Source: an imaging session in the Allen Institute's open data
# Noradrenaline axons in motor cortex pulse together every few seconds while a mouse earns easy water

The noradrenaline axons in this patch of mouse motor cortex never settled. About every two seconds they brightened together for half a second. They did so when a trial began and when the mouse started to lick, but also when it seemed still and ignored the water spout, and after the task had stopped. The cortical neurons among them followed most of these pulses faintly. About one time in ten, when the animal seems to have moved more strongly, they surged as a group.

One of those neurons had been connected to the spout, so that its activity brought water within reach. The mouse succeeded on every trial in which the apparatus worked, yet the neuron showed no sign of learning. Its resting signal was enough to win, and most of its bursts came after the water had been earned. The session therefore shows how noradrenaline axons and motor cortex behave when reward is almost free. The measurements come from 15 minutes in one mouse, plus a short rest beforehand.

## The circuit and the experiment

The locus coeruleus, a small brainstem nucleus, supplies the cortex with noradrenaline. From other work, its axons follow arousal and movement (Collins and colleagues, eLife, 2023), and its cortex-projecting cells signal outcomes that differ from expectation (Nature, 2026, PMC13754599). That makes it a candidate teacher, which could tell the cortex when to change its connections.

In this five-month-old, water-restricted female, noradrenergic neurons carried a fast green calcium sensor in their axons, delivered by a virus aimed at the locus coeruleus. Cortical neurons, presumably mostly excitatory, carried a red one. Both were imaged 19 times a second in a field about 0.55 mm wide and 150 µm deep, in upper layer 2/3 of primary motor cortex. The field yielded 130 active neurons, with silent ones uncounted, and 158 small sites lying on axons. Single sites were dim, so "the axons" below means their signal pooled over the field. Percentages of activity are changes in fluorescence, which reports calcium and not the release of noradrenaline itself.

On each trial the spout withdrew and a tone sounded. The brighter one chosen cell became, the faster the spout came back. This cell is called the conditioned neuron. If the spout arrived within 10 seconds, the next lick released water, and the next trial waited until the cell had briefly fallen quiet. Mice can learn within minutes to raise such a cell's activity above that of its neighbours (Daie and colleagues, bioRxiv, 2026). This mouse completed 80 trials, and its earlier training is unknown.

Licking jolts the brain slightly, and those jolts, with an artefact from the water valve, served to align images and behaviour to about 50 ms. Licks registered only when the tongue reached the spout, and brain motion is the only sign here of other body movements.

## The axons pulse as one, with or without a task

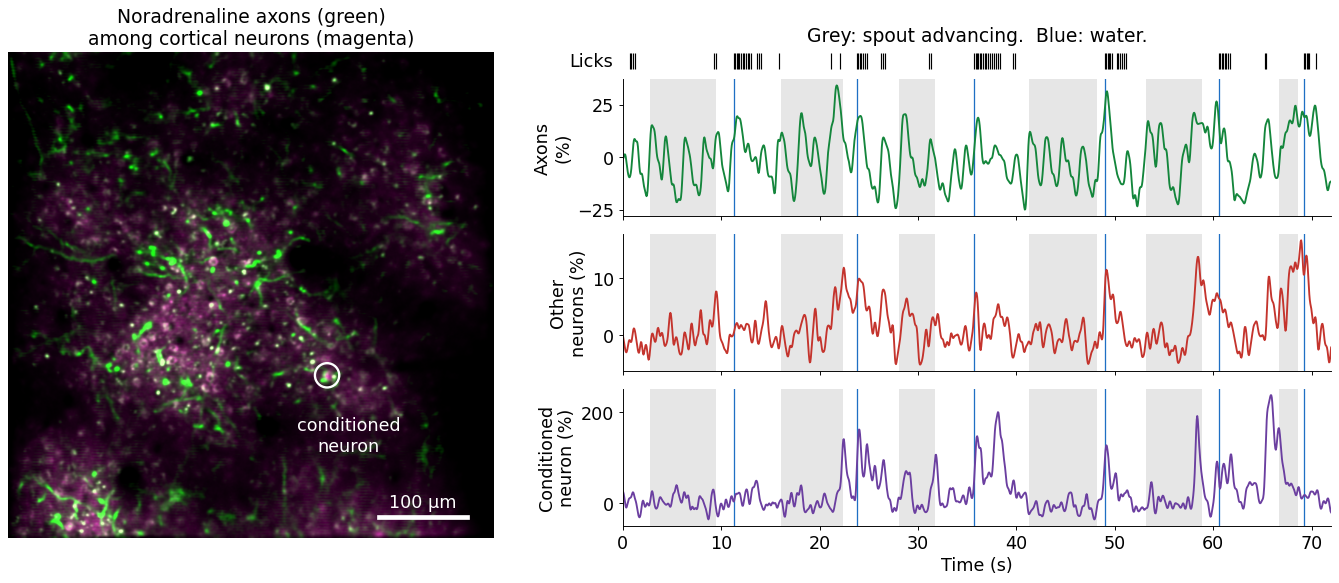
The figure shows the field and 72 seconds of activity. The axons produced 337 pulses in the session, about 22 a minute (16 to 27 with stricter or looser definitions). The median interval was 2.3 seconds, and half of the intervals lay between 1.8 and 3.3 seconds. The pulses had a mild preference for about 0.4 cycles per second, but they were too irregular to be a clock.

The whole field received much the same message. Of the 158 axon sites, 129 rose and fell significantly with distant sites, and only one went against them. The two halves of the field correlated at 0.6, nearly the most that imaging noise allowed. Pairs of bright sites correlated at only about 0.05 as recorded, but at roughly 0.7 to 0.95 with that noise discounted. Sites 400 µm apart were about as alike as sites 70 µm apart.

The task explained rather little of this. Forty percent of pulses came more than a second from any lick or trial start, close to the 44% expected of random moments. The axons pulsed 18 times a minute while the mouse left the waiting spout untouched for 50 seconds, and 22 times a minute after the last trial. Task events predicted 21% of the axons' variation in held-out stretches of the recording, whereas brain motion predicted 36%. Because licking moves the brain, the two together did little better than motion alone.

Most distinct shifts of the brain, about 80%, came with a pulse, but pulses did not need them. About a third occurred while the brain moved less than a micrometre. While the mouse ignored the spout and after the task, the axons fluctuated about 85% as strongly as during it. Their correlation with the brain's displacement, 0.47 during the task, was then near zero.

The pulses are therefore unlikely to be fibres sliding in and out of focus. A shift of focus should also brighten some fibres and dim others, but these brightened together. Granules that glow in both colours, presumably inert pigment, changed only a fifth as much as the axon sites. Leakage from the red sensor was about 3% or less.

The likely source is a shared drive to the locus coeruleus, which movement adds to. The pulses in still periods could reflect internal swings of arousal or movements too small to shift the brain. Noradrenaline axons are known to respond even to whisker twitches, largely in step across millimetres of cortex, although some go their own way (Collins and colleagues). Noradrenergic cells also inhibit themselves and each other after firing, which could space the pulses. A similarly loose rhythm near 0.4 cycles per second, to which locus coeruleus cells lock, has been described in the forebrain of awake rats (Xiang and colleagues, Frontiers in Cellular Neuroscience, 2023). Whether it is the same rhythm is a guess. The unity seen here may also be exaggerated if many of the fibres are branches of a few cells.

## The axons mark beginnings, and the pulse starts before the water

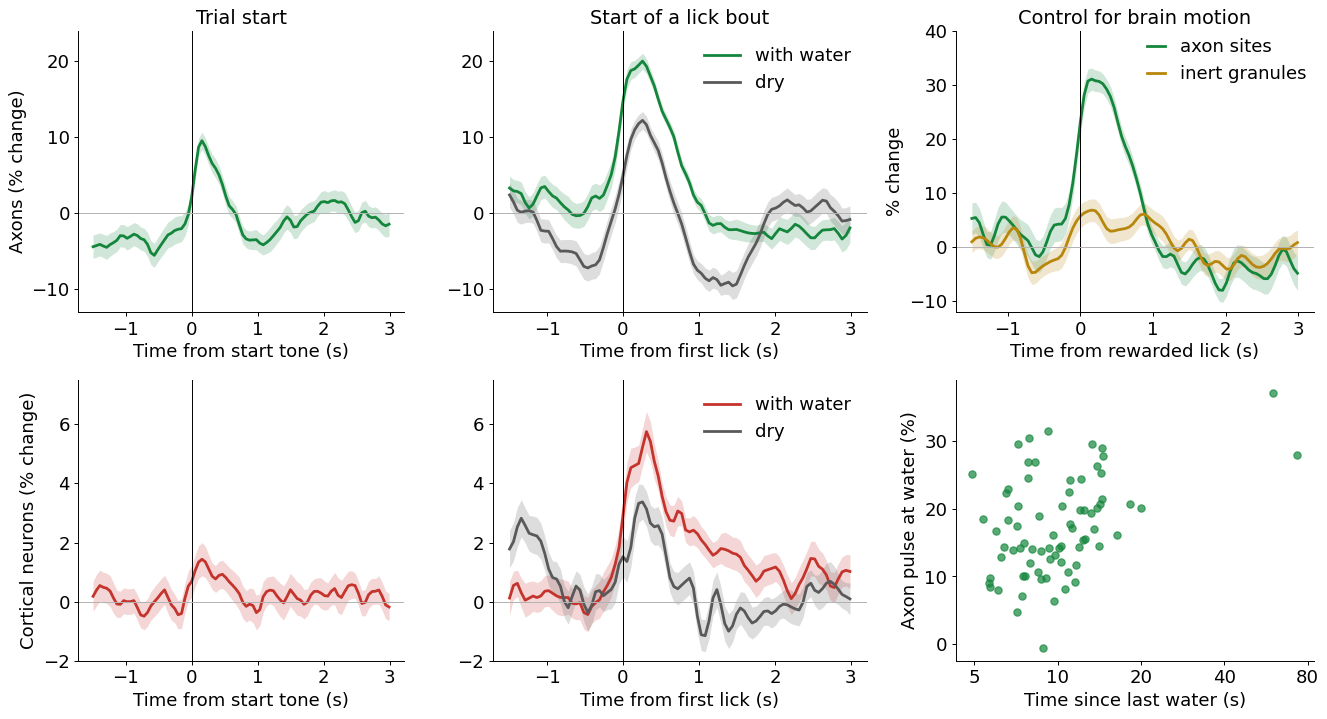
At the start of a trial the axons brightened by 11% on average, rising on 62 of 80 trials and peaking 0.13 seconds after the tone. The brain did not move measurably more at that moment, and the response held on trials with no licking nearby. It was already under way at the tone, so the withdrawal of the spout 0.18 seconds earlier may have triggered it. The five tones that sounded with the spout already away drew no average rise, although three of them caught the axons already high.

The larger pulse came with the lick that released water. It averaged 16% and appeared on 68 of 75 rewarded trials. At the axon sites alone, which hold less background light, it reached about 30%, as the motion control in the figure shows. It began 0.1 to 0.2 seconds before the tongue touched the spout and reached half its height about 50 ms before, so water cannot have started it.

It was also brief. Even in the 21 drinking bouts that lasted more than 1.5 seconds, the axons were back near their average level after one second, while the tongue kept working. The spout's arrival was not sufficient either. On the 25 trials in which the mouse waited more than a second before licking, the axons did not rise at arrival, and they pulsed when the lick came.

Dry licks, which brought no water, drew almost as large a rise. Measured from the level just before the bout, it was about nine tenths of that in rewarded bouts that likewise began after a pause (p = 0.3). It peaked lower, 12% above the axons' average against 20%, largely because it started from a trough. The axons dipped 9% below average after dry licks, but they had been nearly as low beforehand, so the dip need not signal a missing reward. Of the 57 dry bouts, 46 were brief returns to the spout after drinking, and dry bouts typically held two licks against nine for rewarded ones.

The simplest reading is that the locus coeruleus is excited by abrupt events and by the launch of an action, and then falls quiet. Most of what looks like a reward response probably belongs to the act of going for the reward.

## The pulse may grow with the wait

The pulse at water tended to stand higher when more time had passed since the previous drop (rank correlation 0.35, p = 0.002, 74 intervals). It stood 21% above the axons' average after the longest third of waits, against 15 to 17% after shorter ones. The largest at any reward, 37%, came when the mouse returned to the spout it had been ignoring, after a minute without water. The cortical neurons showed no such relation (0.01).

Waits lengthened through the session, but the trend survived allowance for trial number and brain motion (0.28), and removal of the two longest waits (0.30). It is nevertheless tentative. It fell to 0.10 when the slow drift in the axons' brightness was left in, and to about 0.15 when each pulse was measured from the level just before it. A longer wait might make water more valuable or less expected, or it might simply call for a larger shift from rest to action. The size of the pulse did not predict how the conditioned neuron's activity changed on the next trial (0.14, p = 0.24).

## Cortical neurons follow the pulses faintly and sometimes surge

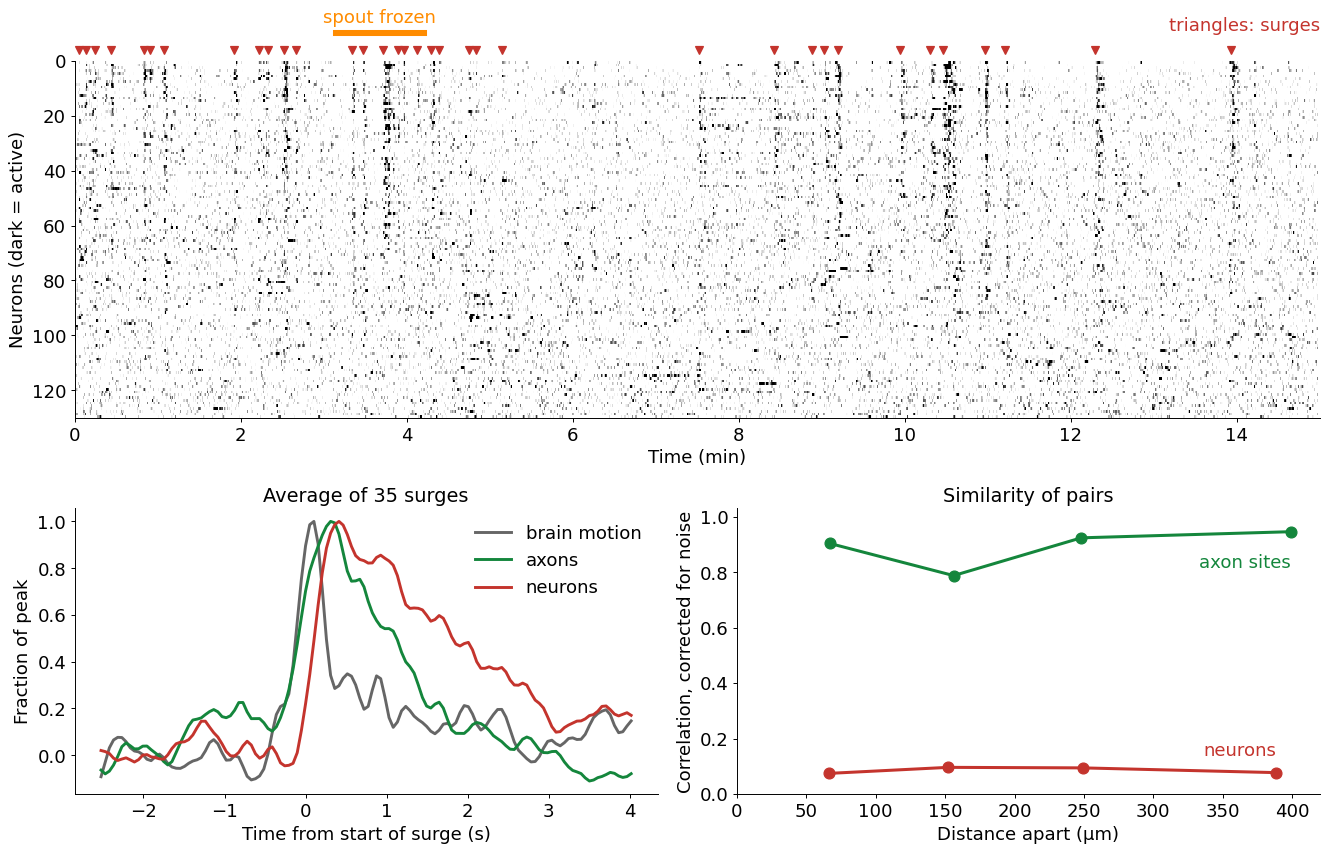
Of the 130 neurons, 85 rose and fell with the axons more than time-shifted data would allow, and four did the opposite. The surrounding tissue also brightened with the axons, but with that glow subtracted only one of 130 background patches passed the same test. The coupling of a typical neuron was weak, with a correlation of 0.09, but it was a stable trait. Neurons ranked much the same in the two halves of the session (0.81). The population as a whole correlated with the axons at 0.54, and at 0.36 once brain motion was allowed for.

The population also produced 35 surges, each lasting about two seconds, which appear as vertical stripes in the figure. Averaged over all surges, 81 neurons, or 62%, were excited and four suppressed, although only about 15% stood clearly above their usual range in any one surge. Virtually every surge peaked while the axons were above their average, typically in the top 5% of their range. The reverse did not hold, for only a tenth of axon pulses came with a surge.

Fourteen surges began within a second of water, but at one point the mouse went on earning rewards for more than two minutes without any. Thirty of the 35 began with brain motion in the top fifth of its range, so they probably mark larger movements of the body.

Within a surge, brain motion and the axons rose first and the neurons about 0.2 seconds later. At licks the axons led by only about 40 ms, which is indistinguishable from zero. The green sensor is the faster one, so neither lead shows that noradrenaline drives the neurons.

A common input to both brainstem and cortex, related to movement and arousal, would explain much of this. On that reading, the locus coeruleus responds clearly to slight stirrings, whereas these cortical cells need a large or particular movement to respond strongly.

## The neurons are diverse, intermingled and mostly indifferent to the trial

Despite their shared surges, the neurons were far more individual than the axons. Pairs correlated at about 0.09 with noise discounted (0.02 without), and near neighbours were no more alike than cells 400 µm apart. The conditioned neuron's seven closest partners in activity lay 140 to 330 µm away from it.

The rewarded lick was the only task event that engaged many cells. It excited 39 neurons, or 30%, and suppressed two, with most responses peaking within half a second. Six neurons were excited by the trial start and at most four just before the spout arrived. None was reliably changed between 0.5 and 1.5 seconds after the tone, when a mouse that was driving the spout should have been at work.

Nearly two thirds of the neurons had no detectable response to any task event. Of these, 46 still joined the surges. Another 27 followed neither task, surges nor axons, but they were among the noisiest cells. Of the 39 neurons with the clearest signals, only two were unrelated to everything. Cells that seem unresponsive in this task are thus often engaged by something the task does not measure. Their scattered arrangement suggests that a neuron's role depends on which inputs it selects, and little on its position within half a millimetre.

## The conditioned neuron won without measurably changing

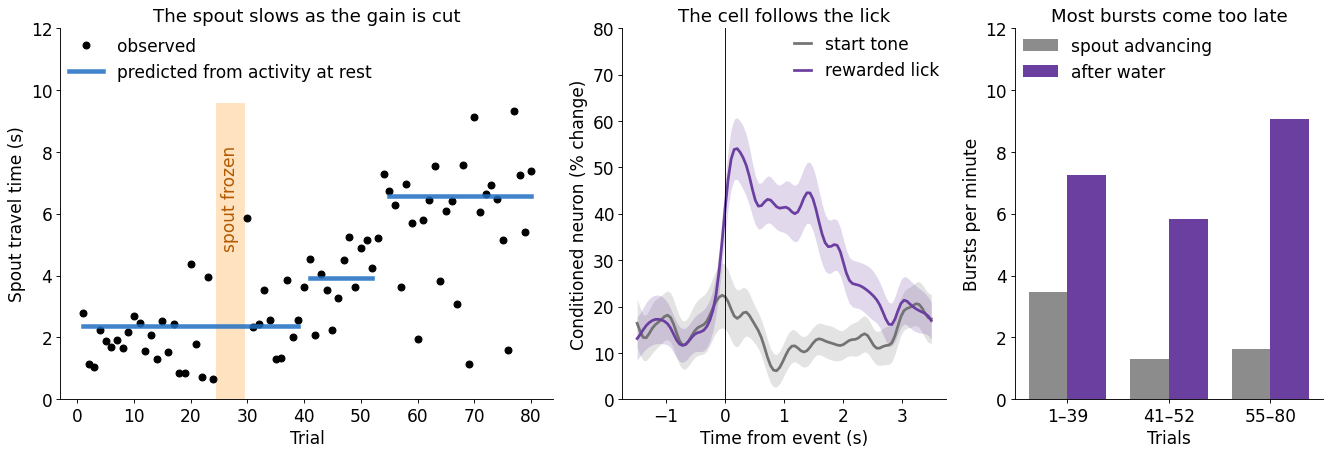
The conditioned neuron had the largest response to the rewarded lick of all 130 cells. It also had the highest correlation with the axons, 0.38, although it ranked eighth once its unusually clean signal was allowed for. It was not excited by the tone.

Counted at their peaks, as in the figure, its bursts came 1.9 times a minute while the spout was advancing and 7.4 times a minute between the water and the next trial. Only 9 of its 65 bursts peaked in the period when they could help, less than half the share expected by chance (p < 0.001). Some began before the water and peaked after it, so counting from their onsets narrows the gap to 2.5 against 5.4 a minute. Even so, on 63 of the 75 successful trials the spout arrived before any clear burst had begun.

This was possible because the brightness needed to move the spout lay below the cell's usual resting level. Between bursts its signal, much of it imaging noise, exceeded that threshold in 65% of frames, and the spout crept forward regardless.

The experimenters twice made the task harder, cutting the spout's gain to 58% and then 30% of its starting value. Median travel time lengthened from 2.1 to 4.2 and then 6.3 seconds. The neuron's activity during three minutes of rest before the task, passed through an approximate rule calibrated on the trials themselves, gives 2.4, 3.9 and 6.6 seconds. At the hardest setting the cell exceeded the threshold by no more than it had at rest, and its resting activity would have succeeded on most trials, about 97% under that rule.

The neuron did not detectably compensate. Its activity during the spout's travel averaged 17% above baseline at the easiest setting and 19% at the hardest (p = 0.96), although such variable trials could hide a real change. It did have influence, since trials with more activity were faster, and three of the hardest finished in under two seconds. The mouse did not turn those into a habit. Instead it slowed down, taking 1.1 seconds to collect the water late in the session against 0.4 seconds early on, perhaps because it was less thirsty.

The probable reason is that water followed bursts and silence alike, leaving little difference in outcome to reinforce. A cell whose bursts mostly follow the reward may also be a hard one to train.

## An accidental minute without reward

All five failures, trials 25 to 29, fell in a period of about 64 seconds when the link from neuron to spout stalled. The tones continued, but the spout stayed away whatever the neuron did. This was the only time that the mouse waited and got nothing.

The cortex surged six times in that minute, against about twice a minute otherwise. All six surges began 6 to 11 seconds after a tone, well past the two seconds or so in which the spout had been arriving. The conditioned neuron burst five times, to no effect. It is tempting to see a mouse growing restless as its water became overdue.

The evidence is thin, however. Surges clustered as densely elsewhere in the session. The axons' average level was only about 3.5% higher than in the minutes on either side, within their ordinary variation (p = 0.17). They went on pulsing, 19 times a minute, and gave no clear sustained signal that the rules had broken.

## What this suggests about the system

In this session, noradrenaline axons delivered a frequent, brief and nearly uniform signal. Trial starts and movements set it off, but it also ran on without any visible prompt. The neurons among the axons responded selectively and in scattered groups. An axon pulse came at nearly every one of 75 rewards, and the conditioned neuron did not measurably change. That says little about whether noradrenaline can teach, since the cell had seldom burst to earn the reward.

One guess follows from the numbers. The axons pulsed more than four times for every drop of water, so a pulse alone tells a synapse little about whether the last action paid. If noradrenaline helps to train this cortex, the lesson may lie in the size of the pulse, or in its coincidence with another signal. A session in which resting activity could not win would test that.

